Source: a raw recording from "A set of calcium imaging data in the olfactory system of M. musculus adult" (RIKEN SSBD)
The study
In vivo two-photon GCaMP imaging of sensory neuron cell bodies, their axon terminals in bulb glomeruli, and mitral/tufted cells, comparing activity during nasal airflow and during odors.

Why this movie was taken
It is one trial of many in a series on mechanosensory (airflow) responses, not chosen for what it shows; it may be uneventful. It films olfactory sensory neuron cell bodies in the olfactory epithelium of a living adult mouse (GCaMP variant not recorded). The site and an odor of unknown identity are inferred from the folder name 'OE_odor'. Artificial sniffing is inferred at one cycle per 0.6 s. No stimulus times were recorded; odor onset is only estimated, at about 49 s. Both panels show the same 509 x 24 µm strip, 0.66 µm per pixel. Top: fluorescence in gray, fixed contrast, lightly smoothed. Bottom: dF/F against the mean of 42-47 s, blurred 3 µm: black no change, red +18%, yellow +48%, white +90% or more, blue -15%, cyan -30%. 282 frames, 0.106 s apart, each the mean of 3 scans, cover 30.0 to 59.8 s of a 60 s recording. No motion or bleaching correction; airflow may move the tissue; detector offset not subtracted.

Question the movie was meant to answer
Does fluorescence in these cell bodies change during artificial sniffing or around the presumed odor period, and if so where and when?

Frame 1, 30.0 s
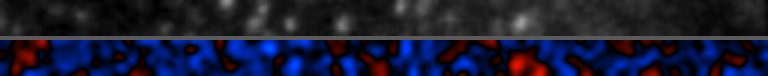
The olfactory epithelium packs thousands of sensory neurons side by side, each sending a dendrite to the mucus surface, where its cilia carry typically one type of odorant receptor, and an axon to a glomerulus in the bulb. In work on this pathway, receptor binding raises cAMP, which opens cyclic-nucleotide-gated channels. Calcium enters, calcium-gated chloride channels amplify the depolarization, and spikes bring further calcium into the soma, where GCaMP reports it. Some of these neurons also respond to airflow pressure, apparently through the same cAMP cascade. The trial therefore asks whether artificial sniffing alone drives the somata, and what a presumed odor adds near 49 s.

At this point the epithelium appears to be at rest or weakly active. About a dozen rounded profiles roughly 10 µm across, the size expected of somata, stand out from dim neighbours; they may hold more calcium, express more GCaMP, or simply lie in focus. Most tissue sits slightly below its later 42–47 s reference in a patchwork that is probably mostly noise. The brightest soma is the exception, sitting roughly 20% above its own reference, perhaps from spontaneous or airflow-driven firing, although a small tissue shift could do the same. One frame cannot separate these.

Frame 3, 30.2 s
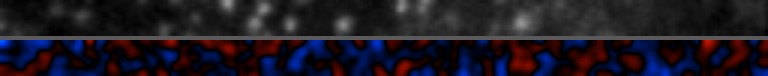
The sensory neurons show no clear response over these 0.2 s, about a third of one presumed sniff cycle. The same somata stay in place and remain the brightest, while the tissue between them goes from mostly just below its reference to an even mix of small rises and dips. That patchwork rearranges from one frame to the next. Somatic calcium, smoothed by GCaMP's decay (typically hundreds of milliseconds), should not flip that fast, so most of it is probably noise. The shared upward drift could be a small airflow-linked tissue movement, since several somata also look slightly crisper after the first frame.

The brightest soma stays above its reference throughout, which makes pure frame noise less likely there, although its excess looks weaker by the end. It may be recovering from earlier firing, but a slight focus change would look similar. Only repetition at the 0.6 s sniff period would point to airflow, and even then tissue motion could follow the same rhythm.

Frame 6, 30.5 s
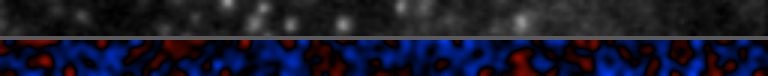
The sensory neurons still show no clear, coordinated calcium response. Most of the tissue slips back just below its reference, as it was at 30.0 s. One swing down, up and down in about half a sniff cycle or more is compatible with an airflow rhythm, but a single swing cannot establish one, and somata and dim background shift together, which fits slight tissue movement or shared noise better than receptor signalling.

The brightest soma remains above its reference, with no steady decline. This weakens my earlier idea that it was recovering from firing, since its excess only fluctuates. The excess also extends onto one flank of the cell, strongest there at 30.3 s, so a small displacement from the later reference position is at least as likely as raised resting calcium.

Beside two mid-strip somata, fluorescence dips most at 30.4 s and largely recovers one frame later, probably too briefly for a real somatic calcium change.

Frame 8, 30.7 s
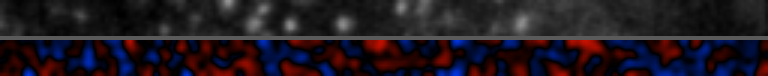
The sensory neurons still show no distinct calcium response, but the tissue as a whole rises again, from mostly below its reference at 30.5 s, through an even mix, to slightly more above than below by 30.7 s. It comes about half a second after the first rise, near the presumed 0.6 s sniff period. Two rises remain too few to establish a rhythm. The change is small and shared by dim tissue and somata, and no set of cells stands out, as would be expected if only some neurons sensed airflow. Slight tissue movement or shared noise therefore remains more likely than synchronous receptor currents.

The soma that had stayed above its reference loses most of its excess by 30.7 s, even as its surroundings rise. After 30.6 s, when the excess lay mainly along its edge, this favours a small displacement over sustained firing. Elsewhere, patches in dim, soma-free tissue keep rearranging between frames, as noise would.

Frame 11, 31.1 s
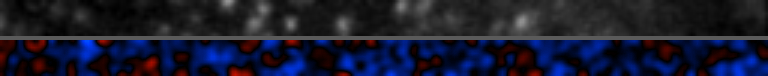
The sensory neurons show no selective calcium response. The whole strip falls together instead, from slightly more above its reference than below to mostly below it by 31.1 s. The tissue was also low at 30.0 and 30.5 s, so this third low makes the spacing roughly 0.5–0.6 s and strengthens the case for a rhythm near the presumed sniff period, although about two cycles is still thin evidence.

The cause is probably not receptor current. Dim tissue falls along with the somata, and several somata look softer and fainter at 31.0 s, then partly sharpen. Airflow rocking the epithelium slightly out of focus would do this, although a weak, widespread airflow-driven calcium modulation is not excluded.

Beside the mid-strip pair of somata, fluorescence dips at 30.8 s, is lowest at 31.0 s and mostly recovers by 31.1 s. The similar dip at 30.4 s came about 0.6 s earlier, so I may have been too quick to treat it as isolated; repeated displacement is a plausible explanation.

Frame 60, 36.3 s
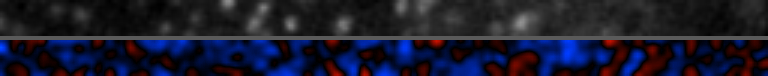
The sensory neurons hold essentially the same state after roughly eight to nine presumed sniffs. The same somata stand out in the same places, and no group has gained or lost calcium. If each sniff fired many cells, GCaMP's slow decay should build up a raised plateau, and none appears. However, a steady plateau also present at 42–47 s would be hidden in the reference.

The shared fluctuation now proves to be a rhythm at the sniff period. From 31.1 to 36.3 s many somata swing together by about ±3% every 0.6 s, dim tissue by under ±1%, and the tissue also slides sideways by about ±0.14 µm at the same period. In-phase swings across so many cells, together with real displacement, point to airflow rocking the epithelium. The brightest soma and its dimmer neighbour about 15 µm away show no reliable rhythm, perhaps because they sit at another depth. A small sniff-locked calcium change in the other cells is not excluded. The strong rises and dips at 35.3 s are gone by 35.5 s in a visibly grainier frame, so they are probably noise.

The brightest soma is again modestly above reference in most frames, so its loss at 30.7 s was temporary. Its excess shifts between body and flank, leaving displacement or slightly higher calcium possible.

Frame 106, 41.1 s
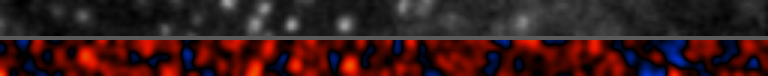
The epithelium most likely shifts briefly in depth here, carrying different neurons into and out of focus; a coordinated calcium response is less likely. Tissue hovers around its reference until 40.5 s and dips at 40.6–40.7 s. By 40.8 s nearly the whole strip is above reference, with several somata sharper and roughly 50% brighter. The rise peaks near 41.0 s and is already subsiding by 41.1 s, probably too fast for somatic GCaMP to decay after real firing.

The soma that had usually sat above its reference does the opposite: it blurs and falls below while the others brighten, then partly returns. Airflow-driven firing would not easily dim one cell in step with its neighbours' rise, but cells at different depths would behave this way. This strengthens displacement as the cause of its earlier excess. A calcium component in the brightening somata remains possible. The excursion is larger than the earlier swings, and precedes the estimated odor onset by about 8 s, so odor is an unlikely cause.

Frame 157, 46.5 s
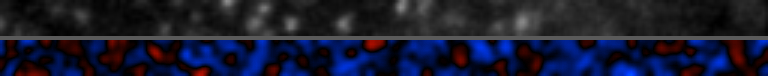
The sensory neurons have settled back to their earlier state, still before the estimated odor onset. The excursion was over almost at once: somata that stood 36–46% above reference at 41.0 s had fallen to 15–19% one frame later and to within about 6% by 41.2 s. GCaMP signals usually halve over a few tenths of a second (dissociation about 1–5 per second for common variants at 20 °C, PMC5138832), so a near-complete fall within 0.2 s favours cells returning to their usual depth over decaying calcium. The soma that blurred recovered over the same frames. No new somata have appeared, so the excursion left no lasting recruitment of neurons.

The frames from 42 s on lie inside the reference, so an average change near zero is built in and cannot show that the cells are silent. Swings around it remain informative, and the sniff-period rhythm is clear: from 41.8 to 46.5 s many somata rise and fall together by roughly ±3.5% every 0.6 s, with dim tissue following at about ±1%. The tissue still slides by about 0.1 µm at that period, and the formerly dipping soma and its neighbour still show no reliable rhythm. Movement remains the simplest cause, and selective airflow responses remain undetected.

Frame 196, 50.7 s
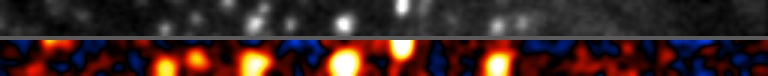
A subset of the sensory neurons switches to a strong, sustained rise in calcium, the first convincing response in this trial. The neuron beside the formerly brightest soma leads at about 48.4 s, some 0.6 s before the estimated odor onset. Three strong mid-strip responders follow at roughly 48.6–49.0 s, the two weaker ones further along at 49.1 s, and a seventh, cut by the strip's edge, creeps up from about 49.2–49.7 s. By 50.7 s four somata are about 85% or more above reference, the next two about 60% and 45%, and the edge cell about 20–25%. Several other visible somata and most dim tissue stay near theirs. The formerly brightest soma barely changes, although its neighbour about 15 µm away has risen strongly. Unlike the brief, shared excursion near 41 s, this pattern is difficult to explain by a focus shift.

The selectivity and timing fit an odor activating neurons whose receptors bind it, and the same seven cells respond at about this time in three other trials of this field. Onset spreads over about one to two sniffs, and the weaker cells are the later ones, probably because lower-affinity receptors need more odor. Since the order also runs along the strip, odor spread is possible. Calcium builds over 1–2 s, as expected if successive inputs sum. Small shared dips near 48.3 and 48.9 s also appear in nonresponders, so they probably reflect the tissue's movement.

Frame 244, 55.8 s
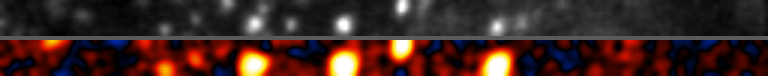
The responding neurons have diverged. Four still hold high calcium, while the leftmost strong responder has fallen from about 60% to roughly 25–35% and its weaker neighbour from about 45% to about 20%. Both began to fade near 52 s. The responder beside the formerly brightest soma has instead strengthened since 50.7 s, and the cell cut by the strip's edge has crept up to about 30%. The formerly brightest soma remains near its reference, and no further cells have joined.

Elevation about 5 s later outlasts GCaMP's usual decay after a brief burst, so the four cells are probably still being driven by lingering odor or prolonged transduction. The fading pair may adapt faster: calcium-calmodulin feedback desensitizes the olfactory cyclic-nucleotide-gated channel (PMC12549891). Alternatively, their receptors may bind the odor weakly and drop out first as its concentration falls. Local focus drift is an unlikely cause, because the same two cells fade at nearly the same pace in three other trials of this field. In other work, too, each neuron's response waveform is stable across trials of one odor (PMC7335155). Odor offset is unknown, so receptor drive and adaptation cannot be separated.

A small sniff-period rhythm of about ±3% persists, but nonresponding somata share it, so it does not mark odor drive. The dip at 55.4–55.5 s in several responders and much dim tissue, largely recovered by 55.8 s, also fits slight movement better than somatic calcium.

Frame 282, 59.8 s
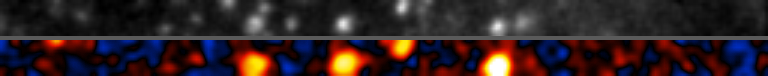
Calcium is now receding in most of the responding sensory neurons, but at different rates. Three of the four strong responders have declined from about 90% or more above reference at 55.8 s to roughly 60%, 70% and 80% over 58.7–59.6 s. They drop lower, to about 40–65%, only in the last two frames. The responder beside the formerly brightest soma still exceeds the ceiling of the relative-change scale, but its raw fluorescence has fallen by only about 6%, against 10–13% in the other three. The fading pair has sunk close to background fluctuation, and the cell at the strip's edge has slipped to about 20–25%.

A fall over seconds is slower than GCaMP's usual decay alone, so receptor drive is probably waning, through odor clearance, adaptation, or both. The holdout may have a receptor with higher affinity or may adapt less; differences in calcium extrusion are also possible. The final drop at 59.7 s also appears in dim tissue and nonresponding somata and partly reverses, suggesting movement on top of this decline.

The trial thus shows a selective, prolonged response near the presumed odor, which has not fully recovered when the recording ends. The sniff-period rhythm is real, but its sharing across cells fits tissue movement better than sniff-locked calcium.

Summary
Each olfactory sensory neuron typically expresses one receptor type. In other work, receptor binding raises cAMP and opens cation channels, and the resulting spikes bring calcium into the soma, where GCaMP reports it. From 30.0 to about 48.3 s, the visible somata kept a stable pattern with no selective response. Many rose and fell together by about ±3% every 0.6 s while the tissue slid sideways by about 0.1 µm at the same period, which fits airflow rocking the epithelium. A larger excursion near 41 s, over within about 0.4 s, also fits movement: some somata sharpened as another blurred. Similar excursions, with the same cells rising and falling, occur at other times in two sister trials.

Calcium then rose in seven neurons among neighbours that changed little. The cell beside the formerly brightest soma led at about 48.4 s, three strong cells followed at 48.6–49.0 s, two weaker ones at 49.1 s, and a weak cell at the strip's edge by 49.7 s. The four strong cells reached about 85% or more above reference by 50.7 s. The two weaker ones peaked near 50–65% and faded from about 52 s. By 58.7–59.6 s three strong cells had declined to roughly 60–80%, while the first to respond stayed above the scale's ceiling. Odor-driven transduction is the likely cause, with receptor drive waning at different rates.

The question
Around the presumed odor period the answer is yes: seven somata rise, beginning between about 48.4 and 49.7 s, and four remain strongly elevated at 59.8 s. The same seven respond with closely similar timing in three other trials of this field, so the response is locked to something in the trial. The first rise precedes the estimated 49 s by about 0.6 s, so that estimate may be late. Without stimulus records, odor remains the probable cause.

For artificial sniffing, fluorescence does change at the sniff period, throughout the recording, in many somata and more weakly in dim tissue. It is in phase in responders and nonresponders, keeps a similar fractional size in somata before and during the odor response, and accompanies a measurable tissue shift. The brightest soma shows no reliable rhythm before the odor, nor does its responding neighbour. Movement is therefore the simplest cause. A small calcium modulation within it, or a steady plateau hidden in the reference, is not excluded.

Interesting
1. Responders lose calcium at different rates. This could reflect receptor affinity as odor clears, adaptation or calcium extrusion. I am confident of the divergence, because the same cells fade early or hold in three other trials, which makes focus drift unlikely; the cause is open. Several concentrations, with measured odor delivery and a calcium-insensitive reference fluorophore, would help separate these.

2. A strong responder lies about 15 µm from the formerly brightest soma, which barely changes. Intermingled neurons with different receptors would explain this, but the nonresponder could be unhealthy or filled with unresponsive GCaMP. I am confident of the contrast. An odor panel, a general activator such as forskolin, and later receptor transcript labelling would test it.

3. Onsets spread over about 0.7–1.3 s, and the weaker cells are the later ones. Sensitive receptors may cross threshold on an earlier sniff, or odor may spread along the epithelium, since the order also roughly follows position. Each cell then climbs over 1–2 s, perhaps summing successive sniffs. The order is clear only for the first cell and the weaker group; the cause is a guess. Varying concentration should change affinity-based delays, while reversing the airflow should reverse a spatial sweep.

